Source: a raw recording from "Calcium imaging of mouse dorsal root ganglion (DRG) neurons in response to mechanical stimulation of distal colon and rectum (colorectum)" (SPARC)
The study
The authors record dorsal root ganglia (DRGs), T12 to S1, still connected to the colorectum ex vivo, to see which neurons respond to mechanical and chemical stimuli at the colorectum and where they lie.

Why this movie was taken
One of many recordings across ganglia, mice and stimuli, not chosen for its content. L1 DRG, male mouse, 8.8 weeks, saline group. VGLUT2 sensory neurons express GCaMP6f (brighter when calcium rises); widefield. The stimulus, read from the file name, is mucosal shear (fluid flow along the colorectal lining; protocol 20-30 ml/min); onset times are not recorded. Only a small share of a ganglion's neurons serve the colon. Top: fluorescence as deposited, reduced in size. Bottom: same field, aligned, each spot's rise over its baseline relative to its surroundings (black none, white 5%), lightly smoothed; it hides field-wide changes, and focus shifts, movement or debris can light it up. Rings or crescents are probably dust. 175 frames, 0 to 34.8 s, one in 20 of 3500 kept, so brief events can be missed. Scale unknown. 'lyr2' probably means a second focal layer (unsure).

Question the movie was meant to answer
Do any neurons in this ganglion change their calcium signal during mucosal shear and, if so, which, when and for how long?

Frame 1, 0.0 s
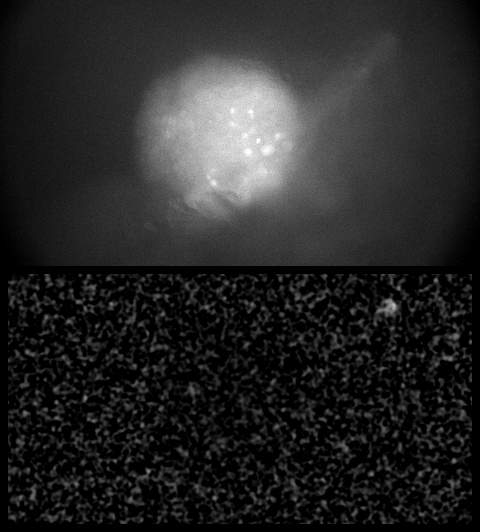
This L1 dorsal root ganglion houses the cell bodies of sensory neurons, each sending one axon branch to the periphery and another to the spinal cord. The rounded ganglion glows above its surroundings, and a faint strand leaving one side is probably its nerve or root. A small minority of these neurons should reach the colorectum, probably through the splanchnic nerves. When flow shears the mucosa, mechanically gated channels in their endings can depolarise them; spikes then travel to the ganglion and can invade the soma, opening voltage-gated calcium channels. GCaMP6f in the VGLUT2 neurons would report this as a quick rise and a slower decay, over roughly a second or more after a burst.

At this moment the ganglion looks quiet. About ten compact somata, mostly in the half nearer the strand, stand out from a diffuse glow that probably comes from out-of-focus neurons. Their steady brightness may reflect high expression, high resting calcium, poor health or simply focus, so it is not evidence of firing. None of them rises above the noise in the change map. The only distinct patch lies at the strand's far end, outside the ganglion, where shifting tissue or debris is likelier than a responding soma.

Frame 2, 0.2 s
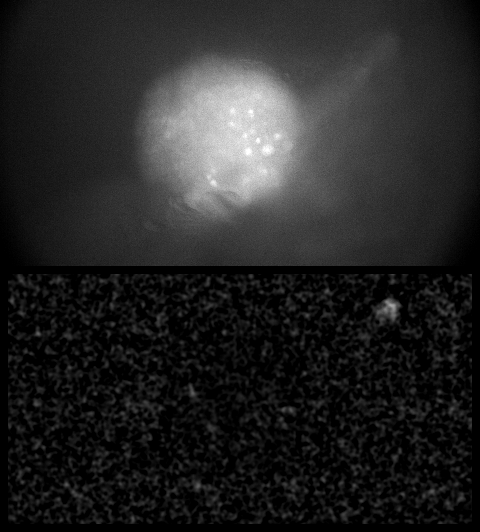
The ganglion's neurons still look at rest: over this fifth of a second, no soma shows a calcium rise that clears the noise. GCaMP6f rises within roughly a tenth of a second of a spike burst in many neurons, so a strong volley arriving just after the first frame could already show. In a closely similar preparation even single spikes usually raised somatic GCaMP6f by more than 3% (PMC6513768), so a sharply focused cell that fired here should soon be detectable. Deep or out-of-focus cells, diluted by the ganglion's diffuse glow, could still be missed, and flow may not have started.

Two very faint patches inside the ganglion, one near the bright somata on the strand side, are too weak to call responses; a real transient should persist and then decay over the next frames.

The patch at the strand's far end persists and has changed outline slightly. Its irregular, shifting shape and position outside the ganglion still favour moving tissue or debris, although calcium signal in axons there cannot be ruled out.

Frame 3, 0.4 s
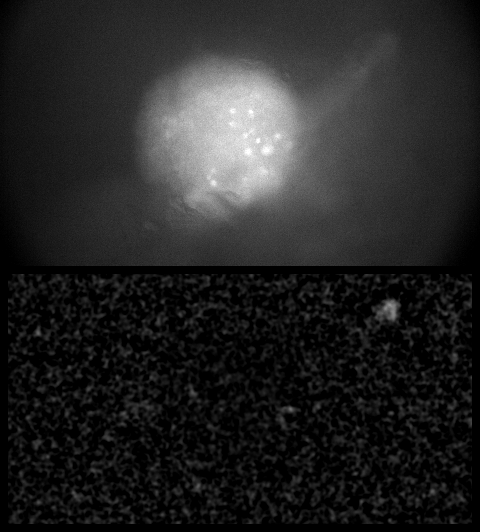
The ganglion shows no clear response yet, but one site needs watching. The faint patch among the bright somata near the strand-side edge is still there and slightly stronger. Persistence across two frames fits the early rise of a weakly active neuron, since spikes arriving in a train would add calcium faster than pumps clear it. However, the patch is a broken arc rather than a filled, soma-sized disc, and it barely exceeds the noise. Its outer limb lies inside a ring-shaped outline at the ganglion's margin, probably dust, where slight tissue movement would leave a crescent; only the inner limb could belong to a cell.

Slight movement is plausible because the outlines of some somata and the folded tissue at the ganglion's margin also look subtly different. The other faint patch inside the ganglion stays about as weak as before, and the patch at the strand's far end persists without the decay expected after a brief burst, so it still tells us little about firing.

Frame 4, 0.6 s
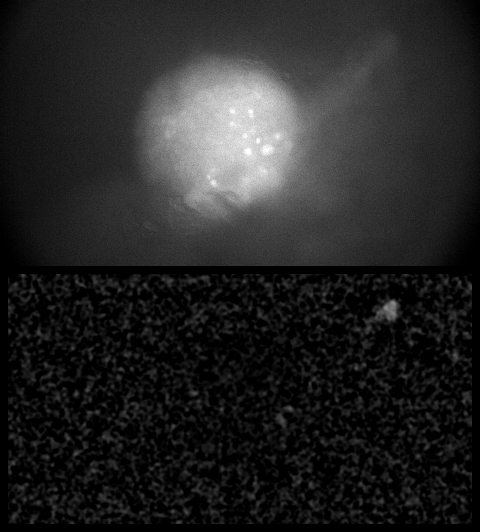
The ganglion remains without a convincing response. The broken arc beside the bright somata near the strand-side edge is still present, but it neither strengthens nor fills in to the size of a soma. A neuron firing a growing train should keep adding calcium throughout its cytoplasm, while one that fired a brief burst should be dimming as calcium is pumped out and buffered. The outer limb, over the ring-shaped outline, is best read as an effect of slight movement. The inner limb, outside the ring, stays level, which fits neither firing course well. Weak, steady firing is still possible there, because calcium entry and clearance could balance, and 0.6 s is short beside GCaMP6f's decay in a soma.

The other faint patch inside the ganglion has sunk almost into the noise, so it gives no support for a response there. The patch at the strand's far end changes texture but keeps about the same strength, as before. Flow at the mucosa may simply not have begun.

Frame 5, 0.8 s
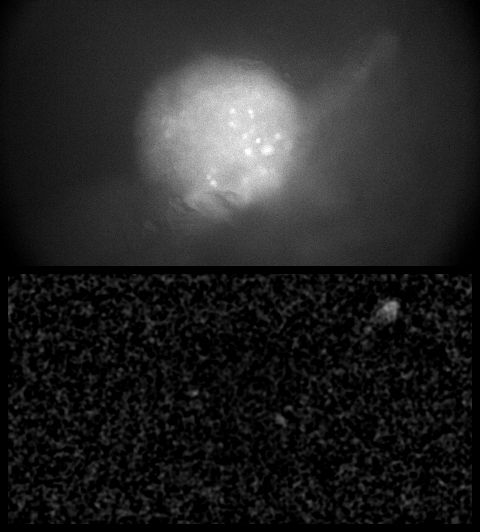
The ganglion still shows no clear response, but the site beside the bright somata near the strand-side edge now reads a little differently. The broken arc has condensed into one compact spot with a fainter fragment next to it, without getting clearly brighter. A compact spot suits a small or partly focused neuron better than the arc did, so weak, steady firing gains slightly. Still, the spot lies at the flank of a bright cell, where a small displacement would also raise the signal on one side, and the change is close to the noise.

The other faint patch inside the ganglion is slightly clearer again in the same place. Its return hints at a fixed source, perhaps a dim cell with fluctuating calcium, but flicker this small is not an event.

The patch at the strand's far end now stretches somewhat along the strand without gaining strength, which fits shifting tissue better than a volley in axons.

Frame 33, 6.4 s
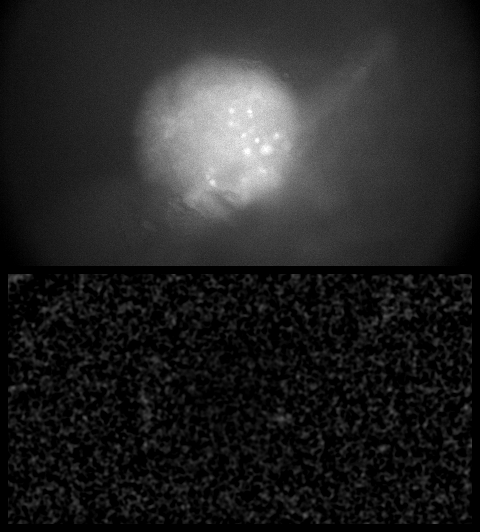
Two neurons now give the clearest calcium transients so far. At about 1.6 s a compact, filled, soma-sized spot beside the bright somata farthest from the folded tissue begins to rise. It reaches about 6% near 4.0 s, dips and rebounds near 5 s, and has almost returned to baseline at 6.4 s. A second spot, between the ganglion's centre and the folded tissue, rises at nearly the same moment to 4-5% and is gone by about 3.4 s. In a closely similar preparation single spikes raised somatic GCaMP6f by over 3% and cleared in 1-2 s (PMC6513768), so the brief cell needs only one or a few spikes, while the longer-lasting one probably kept firing for several seconds.

The ganglion also starts sliding from about 1.2 s, by a small fraction of a soma's width. Neither cell stands out at rest and the bright somata stay nearly constant, so this movement should not create such discs. Flow onset or gut movement might drive both sliding and firing. The spot near the strand-side edge, raised 2-3%, changes outline beside the ring and remains doubtful. The strand-end patch, strong beside a dark area at 5.6 s, fades by 6.4 s, which favours tissue movement.

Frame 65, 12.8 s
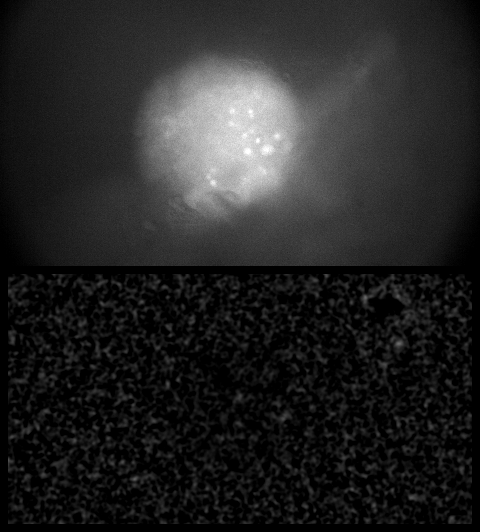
The two neurons that fired early are quiet again: the longer-lasting one is back at baseline by about 6.6 s and neither rises again by 12.8 s. No other soma makes a filled rise and decay, so any early drive to the responders was not matched by sustained somatic calcium. The doubtful spot near the strand-side edge stays weakly raised until about 7.4 s, then only flickers near the noise. A second weak spot among the strand-side somata flickers at the same level around 12.8 s.

The ganglion now rocks in small jerks about every 0.6 s, which dwindle by about 10 s. That regularity fits a mechanical source such as perfusion better than colonic contraction, though sampling could disguise the true rate. At the strand's far end, signal sinks below its surroundings from about 9 s and stays there, with weak brightening at the rim and a compact bright spot at 12.8 s. Axons at rest hold calcium so low that silencing them should hardly dim GCaMP6f, so this reversal supports tissue or debris shifting or leaving focus.

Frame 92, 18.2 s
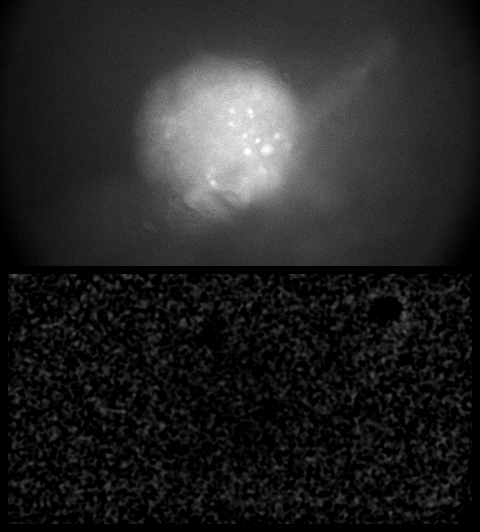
The ganglion's neurons show no detectable firing from 12.8 to 18.2 s: the two early responders stay at baseline and no other soma rises and then decays. The doubtful spot near the strand-side edge, still flickering at 12.8 s, sinks into the noise by about 14 s. A colon afferent firing steadily through sustained flow should hold its soma calcium up, so any flow acting now is not driving strong tonic firing in this focal layer. Mucosal afferents typically answer light stroking with a brief burst (PMC6288476), so silence here would not rule out earlier shear responses.

At the strand's far end the loss of signal persists but is now rounder and more complete, and the compact bright spot near it has gone. A faint second dip, clearest from 17.8 s, lies at the ganglion's margin opposite the folded tissue. Slow drift or tilt of the preparation, or out-of-focus material crossing the light path, would explain both better than changing axonal or somatic calcium; the dim rim may partly reflect the comparison with surroundings.

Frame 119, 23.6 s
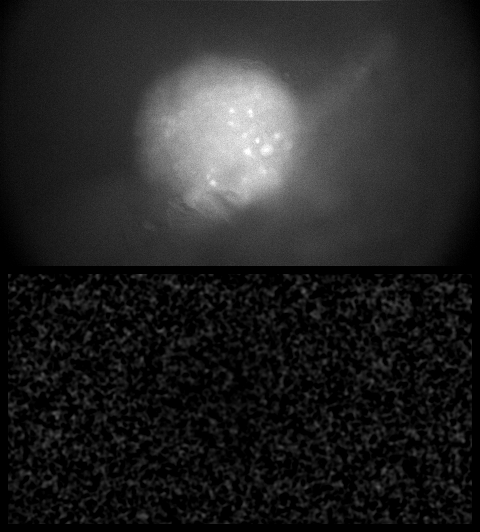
The ganglion's neurons stay silent from 18.2 to 23.6 s: neither early responder rises again, and the bright somata keep their steady glow. Nothing suggests a colon afferent firing strongly in this layer; very sparse or out-of-focus spiking remains possible.

What changes is mechanical. At the strand's far end the loss of signal ends near 19 s and gives way to pulses about every 0.8 s, one of them the patch at 23.0 to 23.2 s that has faded by 23.4 s. The whole ganglion rocks with the same rhythm, by a small fraction of a soma's width, so the pulses at the strand are moving tissue rather than volleys in its axons, and no soma brightens with them. The dip at the ganglion's margin has gone by about 19.6 s. This recovery argues against the lasting drift I suggested earlier and favours reversible displacement. Perfusion or pump pulsation is a likely source of the rhythm, although frames this far apart could disguise its true rate.

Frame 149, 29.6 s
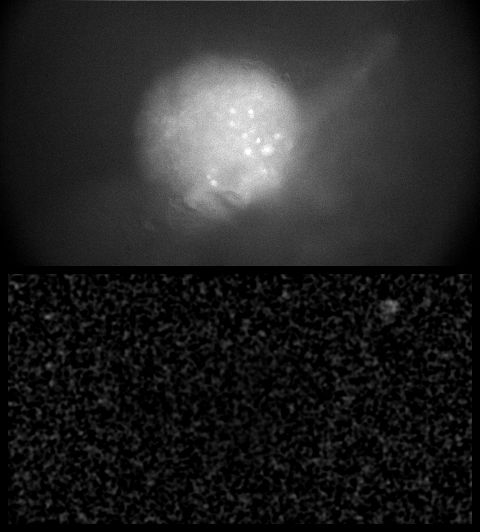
The ganglion's neurons show no detectable firing from 23.6 to 29.6 s: the bright somata hold their steady glow, the two early responders stay at baseline and nothing else makes a filled rise and decay. Sustained strong firing in colon afferents within this focal layer is therefore unlikely here, though very sparse spikes could be missed.

At the strand's far end the signal keeps pulsing about every 0.8 s: present at 28.8 s, almost gone at 29.0 s, faint at 29.2 s and strong at 29.4 to 29.6 s. A darker area lies beside it when it is strong, clearest at 28.8 and 29.4 s. Rhythmic axonal bursts could flicker, but would not readily darken the neighbouring tissue or rock the whole ganglion at the same pace, so the strand or overlying material is moving back and forth. Colonic contractions usually take seconds or longer, so perfusion or pump pulsation remains likelier than gut movement; with frames this sparse, the true rhythm may be faster.

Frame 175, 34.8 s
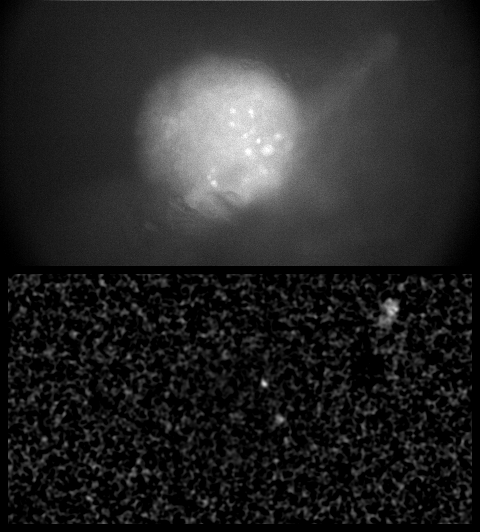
Neurons in the ganglion fire again near the end. A compact spot overlapping the flank of a bright strand-side soma rises from about 32.6 s, peaks near 8% at 33.4 s and has largely decayed by 34.8 s, the rise and fall expected of a brief burst. The longer-lasting early responder then reignites at the same place from about 33.6 s and stands at 4-5%, still rising, when the recording ends.

The tissue changed state first: the rocking stops near 31 s, the ganglion slides the opposite way from its early shift, and the strand's far end becomes steadily raised beside a dark area. Displacement alone fits the spots poorly. The first fades while the ganglion stays displaced, and the recurring cell has now brightened at opposite displacements. Pulsation ending with a shift could mean that flow stopped or changed, making these possible responses to that change, but this is a guess.

Two neighbouring signals are weaker evidence. The strand-edge spot is raised again by about 2% from about 31 s, next to the ring, and the crescent beside it lies inside the ring's outline, so it is probably dust rather than a neuron.

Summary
Mechanically sensitive colorectal endings depolarise under shear, and their spikes travel to the ganglion, where they can admit calcium into the soma and brighten GCaMP6f. Two neurons that are inconspicuous at rest fired from about 1.6 s. One rose about 6%, with two humps, and lasted until about 6.5 s; the other rose 4-5% and was gone by about 3.4 s. The ganglion then stayed silent for some 25 s. Near the end a third cell fired briefly, peaking near 8% at 33.4 s, and the longer-lasting cell reignited from about 33.6 s, still rising at 34.8 s.

The tissue moved too. The ganglion slid from about 1.2 s, jerked every 0.6 s from about 5.6 s, rocked about every 0.8 s from 19 to 31 s, then slid the opposite way. The strand's far end was raised until about 6 s, lost from about 9 to 19 s, pulsed with the rocking until 31 s, and was then steadily raised. That is movement, not axonal calcium.

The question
Yes: three neurons probably change their calcium signal. The longer-lasting cell, beside the bright somata farthest from the folded tissue, is active from 1.6 to about 6.5 s and again from 33.6 s to the end. The brief cell, between the ganglion's centre and the folded tissue, is active from 1.6 to 3.4 s. The late cell, overlapping a bright strand-side soma, is active from about 32.6 to 34.8 s. A spot near the strand-side edge, raised 2-3% until about 7.4 s and again from about 31 s, is doubtful because it borders a ring-shaped outline, although that site brightened as a filled disc in a recording of this layer probably made during distension. A crescent inside the ring is probably dust. Without a flow record, none can be attributed to shear with certainty. Strong sustained firing in this layer is unlikely between about 7 and 32 s, but deep cells could be missed.

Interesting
1. Firing follows both main shifts of the tissue, by about 0.4 s early on and by 1.5-2.5 s after 31 s. The other focal layer's shear recording also shows shifts near 1 and 31 s. They may mark flow starting and stopping, with cells answering each change; confidence is modest. A pump log and repeated timed flow would test this.

2. The longer-lasting cell's site also brightened in the probable distension recording, at about 21-26 s, and twice in the other shear recording, at about 6-9 and 27-30 s. That supports a real neuron but not one locked to shear. It could sense both stretch and shear, a class reported as absent from the mouse splanchnic pathway (PMC6288476), or fire spontaneously or with gut movement. The brief cell's site brightened in the other shear recording, but not in the distension one. Unstimulated trials and nerve block would separate these.

3. The responders at 1.6 s were dim at rest, whereas the roughly ten bright somata mostly stayed steady. High expression, raised resting calcium or damage could explain the bright cells. A calcium-independent marker, a viability dye and a final potassium depolarisation would separate these explanations.

